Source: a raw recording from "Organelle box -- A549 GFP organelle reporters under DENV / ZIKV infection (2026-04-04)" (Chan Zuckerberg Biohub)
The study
Live human lung adenocarcinoma A549 cells, each well carrying one GFP-tagged organelle marker, were imaged in 3D every 6 h on a spinning-disk confocal under three conditions: uninfected, Dengue virus or Zika virus. The collection allows organelles and cell form to be compared across conditions over time.

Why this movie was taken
It is one of nine fields of the uninfected control well (D1) for the EDC4 line; Dengue (D2) and Zika (D3) have one well each. Fields of a well may overlap and are not independent replicates. Left panel: GFP-tagged EDC4, a marker for P-bodies, as the archive's maximum projection, which may not span the whole cell depth; gamma 0.7, contrast fixed across this marker's movies, brightest parts can saturate. Right panel: label-free phase of the same field, one plane, reconstructed from brightfield. 0.352 µm per pixel. Five frames at 0, 6, 12, 18 and 24 h after the first; cells can move, divide or detach unseen between them. No virus was added here and no channel reports infection. Bleaching, drift and focus are uncorrected. The field was not chosen for what it shows and may be uneventful.

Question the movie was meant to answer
Without virus, how do the EDC4-GFP signal, its distribution in cells, and the cells' number and shape compare over 24 h, as a baseline for the infected wells?

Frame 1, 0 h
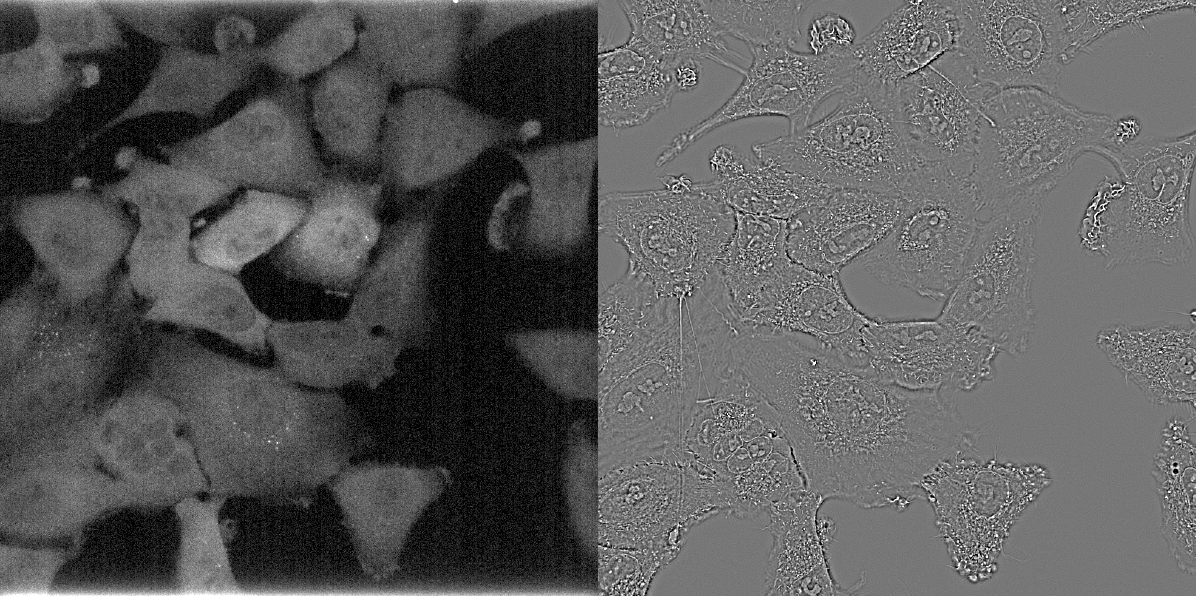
These A549 lung carcinoma cells carry GFP on EDC4, a scaffold on which the decapping enzyme DCP2 assembles with its partner DCP1 (PMC9987799). Decapping exposes an mRNA's 5′ end to the exonuclease XRN1. EDC4 also helps build P-bodies, condensates of decay factors and translationally repressed mRNA that exchange with a soluble cytoplasmic pool. In other work, flaviviruses stall XRN1 on their own RNA and disrupt P-bodies (PMC3939463), so these virus-free cells set the baseline for how much EDC4 normally condenses and how the population behaves over a day.

At this moment condensed EDC4 is rare. A weak haze fills the cytoplasm, with slightly dimmer nuclei in many cells; it could be soluble EDC4-GFP, autofluorescence or both, so the size of the soluble pool cannot be read from it. Only a few cells show small bright puncta, probably P-bodies, notably the broad, flat cells at the lower left and centre and one bright cell beside the central gap; faint ones elsewhere could be lost in noise. Two neighbouring central cells are much brighter, through higher expression or simply greater thickness. The culture is subconfluent, mostly well spread and adherent, with nearly a third of the substrate open to migrate into. One lower-left cell is multinucleate, with at least five separately outlined nuclei, as failed cytokinesis or cell fusion would leave. A few small, rounded granular bodies are probably dying cells or fragments.

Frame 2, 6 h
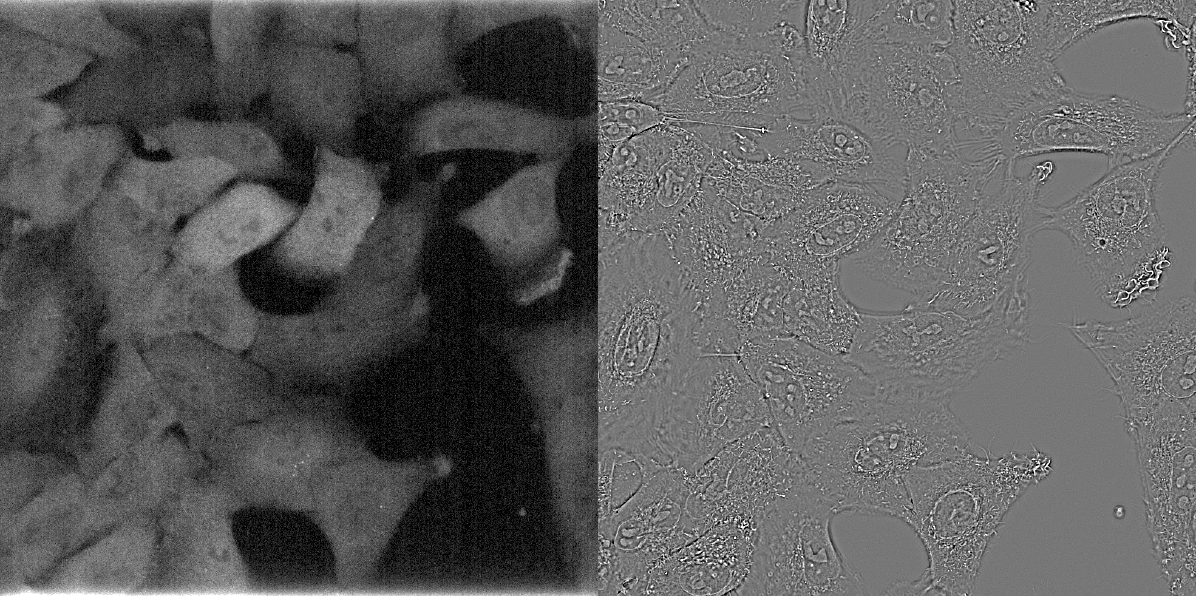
The cells are rearranging by migration and spreading. They now form a nearly continuous sheet on the left, where several gaps have closed, while open substrate remains on the right. The central pair keeps its brighter signal, so this looks like a stable cell-to-cell difference, perhaps in expression; but the right-hand partner dims slightly as it elongates and spreads, so thickness also contributes. More cells crowd the left side; immigration or divisions between frames could explain this, and no clear mitotic figure is visible here.

P-bodies are still sparse. A small cluster persists in a flat lower-central cell, probably the punctate one from before, and the elongating bright cell keeps one clear punctum and a fainter one along its outer margin, but few puncta remain in the broad cell at the left edge. Its condensates may have dissolved into the soluble pool, yet a focus shift or cell replacement is equally plausible. Several rounded bodies have gone, probably detached; the granular one beside the right-hand cell remains. The multinucleate cell can no longer be identified confidently.

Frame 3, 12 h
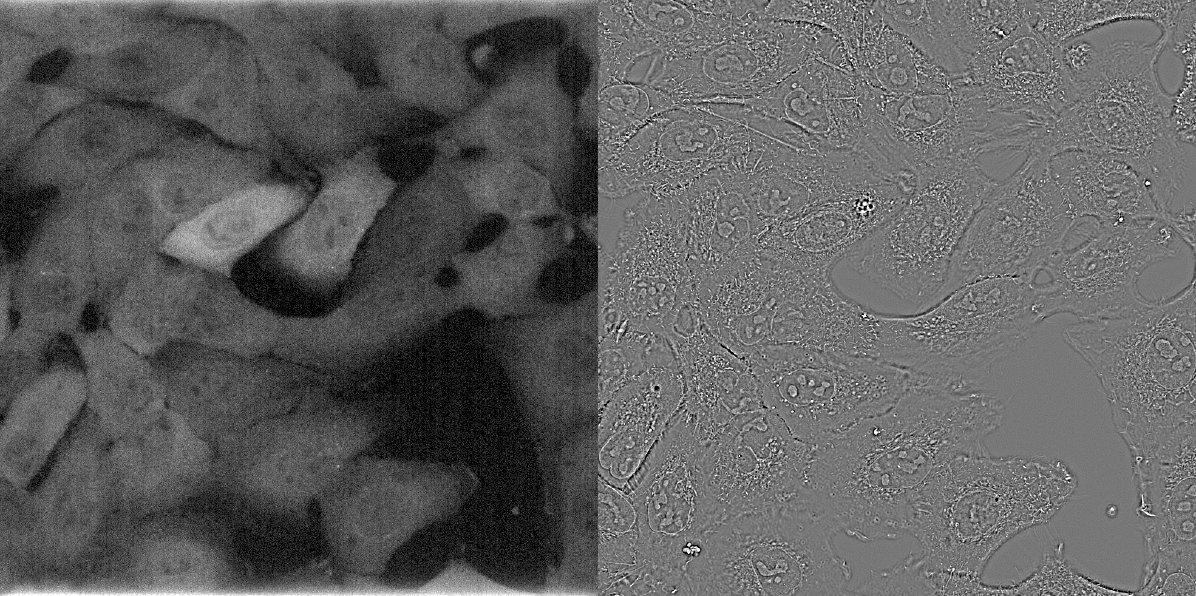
The sheet is closing its remaining space. Cells on the right have spread and met across open substrate, leaving mostly small rounded gaps there, while the large lower-right gap and the crescent beneath the bright pair persist. Two cells now lie where mainly one triangular cell sat at 6 h; they could be daughters of an unseen division or include a migrant. The granular body beside it is gone, probably detached. A cluster of refractile vesicles has appeared at the upper end of the bright left-hand cell, either its own vacuoles or cell debris on or in it.

The central pair still stands out, but its partners diverge: the left one is narrower and brighter, the spread right one has dimmed a little further. Thickness therefore shapes the signal on top of any expression difference. At the left edge, a compact, brighter cell occupies the former broad cell's area, either that cell contracted or a replacement.

P-bodies stay rare: the right partner shows only one or two tiny puncta, and the lower-central cluster is reduced to about one clear spot, perhaps from dissolution or focus. Dark spots in the right partner's nucleus probably mark nucleoli excluding EDC4-GFP; the surrounding signal may include overlying cytoplasm.

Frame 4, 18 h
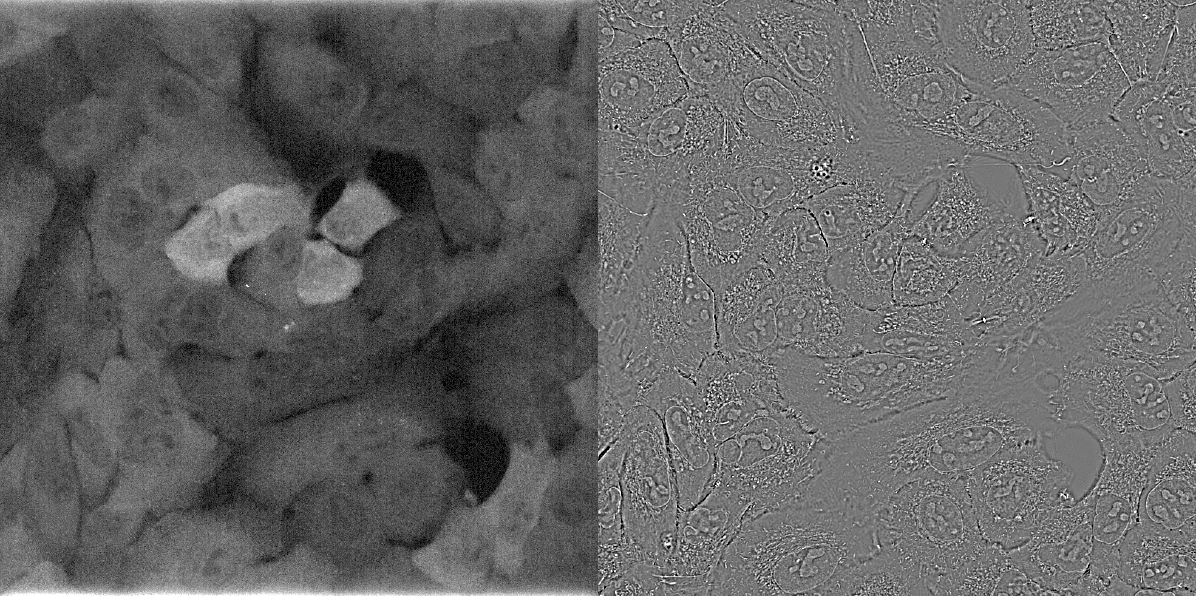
Both bright central cells have probably divided. Where the right-hand one stood lie two compact cells, clearly smaller than it was and similar to each other in signal. The left-hand one, which had a single nucleus at 12 h, is now a wider bright patch with two nuclei and a cell border between them. Daughters share the mother's cytoplasm, so all four would inherit a high level of whatever makes these cells bright. The right-hand daughters are nevertheless brighter than their flattened mother was at 12 h, so compact, thicker shape adds to the signal. Mitosis fell between frames, so both divisions remain inferences.

Migration and spreading have nearly completed the sheet, with only about 2% of the field still open. A dimmer cell fills most of the central gap, and thin, weakly fluorescent lamellae cross the large lower-right space, leaving a small rounded opening; openings also persist beside the upper right-hand daughter.

A few bright puncta now appear in and just below the gap-filling cell, with fainter ones in the broad cell beside the remaining lower-right gap; none stands out in the four bright daughters. These are probably P-bodies, newly condensed, carried in by migrating cells or brought into focus. Their presence in so few cells argues against a population-wide response.

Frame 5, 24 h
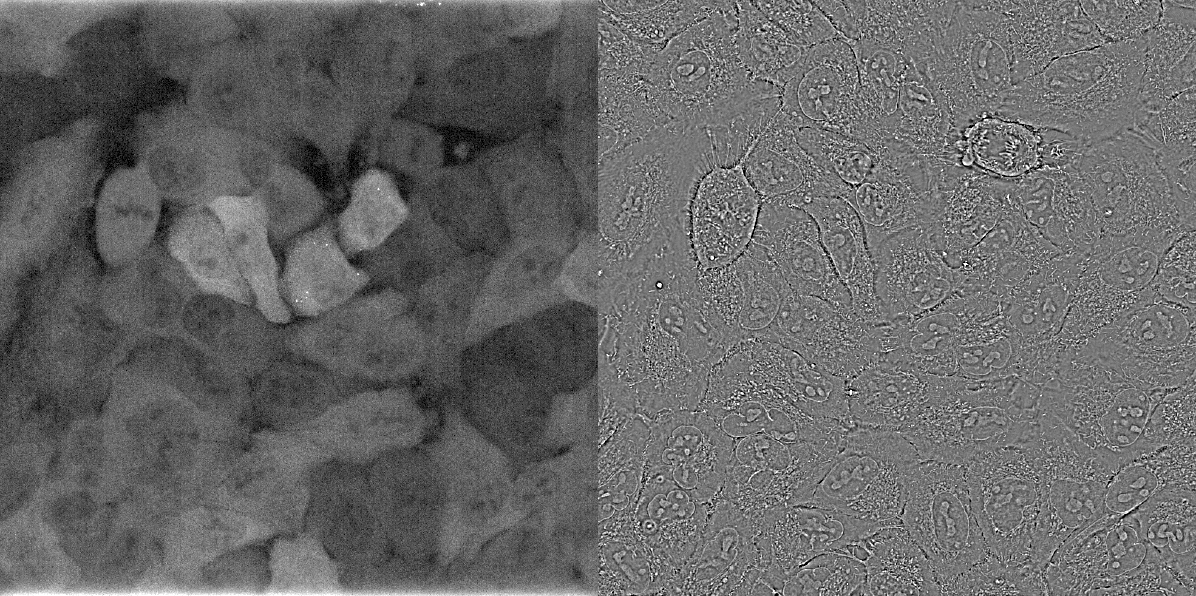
The uninfected population is still proliferating as it reaches near-confluence, with two cells caught in mitosis. The upper-left cell has rounded up on retraction fibres, and a narrow bar across its middle excludes the EDC4-GFP channel's signal, as a metaphase plate of condensed chromosomes would. The rounded, blebbing cell at the upper right is probably in anaphase: two facing sets of rod-like bodies lie about 12 µm apart, each matching a band of reduced signal, as separating chromosome sets would. The bright left-hand daughters are now distinct cells, one long and narrow. More cells share the field, several at the lower left with lobed or multiple nuclei, and the lower-right opening has closed, leaving only narrow gaps near the centre.

Both presumed daughters of the right partner now carry bright puncta, several in the lower one, probably P-bodies. In other work P-bodies disassemble before division, begin to reform late in cytokinesis and grow more numerous through S phase (PMC3534667), so these may be reforming after division, though focus may contribute. The left-hand daughters are about as bright yet show no clear puncta, so overall signal does not predict condensation. The dim cells' earlier puncta are no longer evident. The baseline is thus sparse, changeable P-bodies amid growth, without a uniform shift in the signal.

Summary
EDC4 scaffolds mRNA decapping, exchanging between a soluble pool and P-bodies. In these uninfected A549 cells condensed EDC4 was rare throughout. A diffuse haze filled the cells, but how much of it is soluble EDC4-GFP is unknown: in another field of the same well, a cell with many bright puncta has a cytoplasm only about half as bright as its puncta-free neighbours. Either condensation has emptied that cell's soluble pool, or much of the haze is autofluorescence. Small puncta, probably P-bodies, marked a few flat cells and one bright cell at 0 h, became sparser at 6–12 h, and appeared beneath the central bright cells at 18 h. By 24 h the clearest were in two bright cells.

Meanwhile the cells migrated and spread from a gapped culture at 0 h into a nearly continuous sheet by 18–24 h, and individual cells became more closely packed. Division contributed: both bright central cells were probably replaced by pairs of daughters between 12 and 18 h. At 24 h two cells were in mitosis, one with a bar excluding signal that fits a metaphase plate and one with two separated bands that fit anaphase. Some rounded bodies, probably dying cells or fragments, disappeared early.

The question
The movie answers this partly. Cells with visible nuclei roughly double, from about 27 at 0 h to about 50 at 24 h, though edge traffic contributes and multinucleate cells blur the count. Open substrate falls from about 31% to 22%, 13%, 2% and under 1%. Shape shifts from broad or tapered cells with free edges (0–6 h) to compact neighbours in a sheet (18–24 h). The typical signal in cell-covered area stays within about a tenth of its 0 h value, without a population-wide change in puncta; a smaller change cannot be judged with bleaching, background and focus uncorrected. Bright puncta number only about 4 to 15 per frame in the whole field, most at 0 h; faint ones are lost in noise, and 6 h sampling and projection depth prevent a reliable P-body count. One field cannot describe the well's variation: another field of this well has a strongly punctate cell of a kind absent here. Nor, without infected cells, can it show a viral effect. Infected wells should be compared at matched density.

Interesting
1. High signal may be inherited. Two bright cells at 0–12 h appear to become four by 18 h, and all four are still bright at 24 h. This could reflect reporter copy number or a stable expression state, with cell thickness adding to it. I am moderately confident; imaging every 10–15 minutes would establish lineage, and sorting bright cells with regrowth would test persistence.

2. P-bodies may dissolve and reform in the bright right-hand lineage. A few puncta mark the cell at 0 h, one or two remain at 6–12 h, none is evident in its presumed daughters at 18 h and both carry them at 24 h, whereas the left-hand lineage shows no clear puncta. In other work P-bodies disassemble before division and reform late in cytokinesis, without daughters inheriting the mother's number (PMC3534667). Cell cycle or EDC4 concentration could drive this; so could focus. Confidence is low. A cell-cycle reporter, fast full-depth stacks and DDX6 or DCP1A staining would separate these.

3. A vesicle-filled granular body lies at the bright left cell's upper end at 12 h, and a similar one lies just outside the bright cells' border, over a dimmer neighbour, at 18 h. If it is the same body, debris resting on top or a dying-cell fragment being passed or engulfed fits better than the bright cell's own vacuoles. Confidence is low; membrane, annexin V and lysosome labels in 3D would tell.

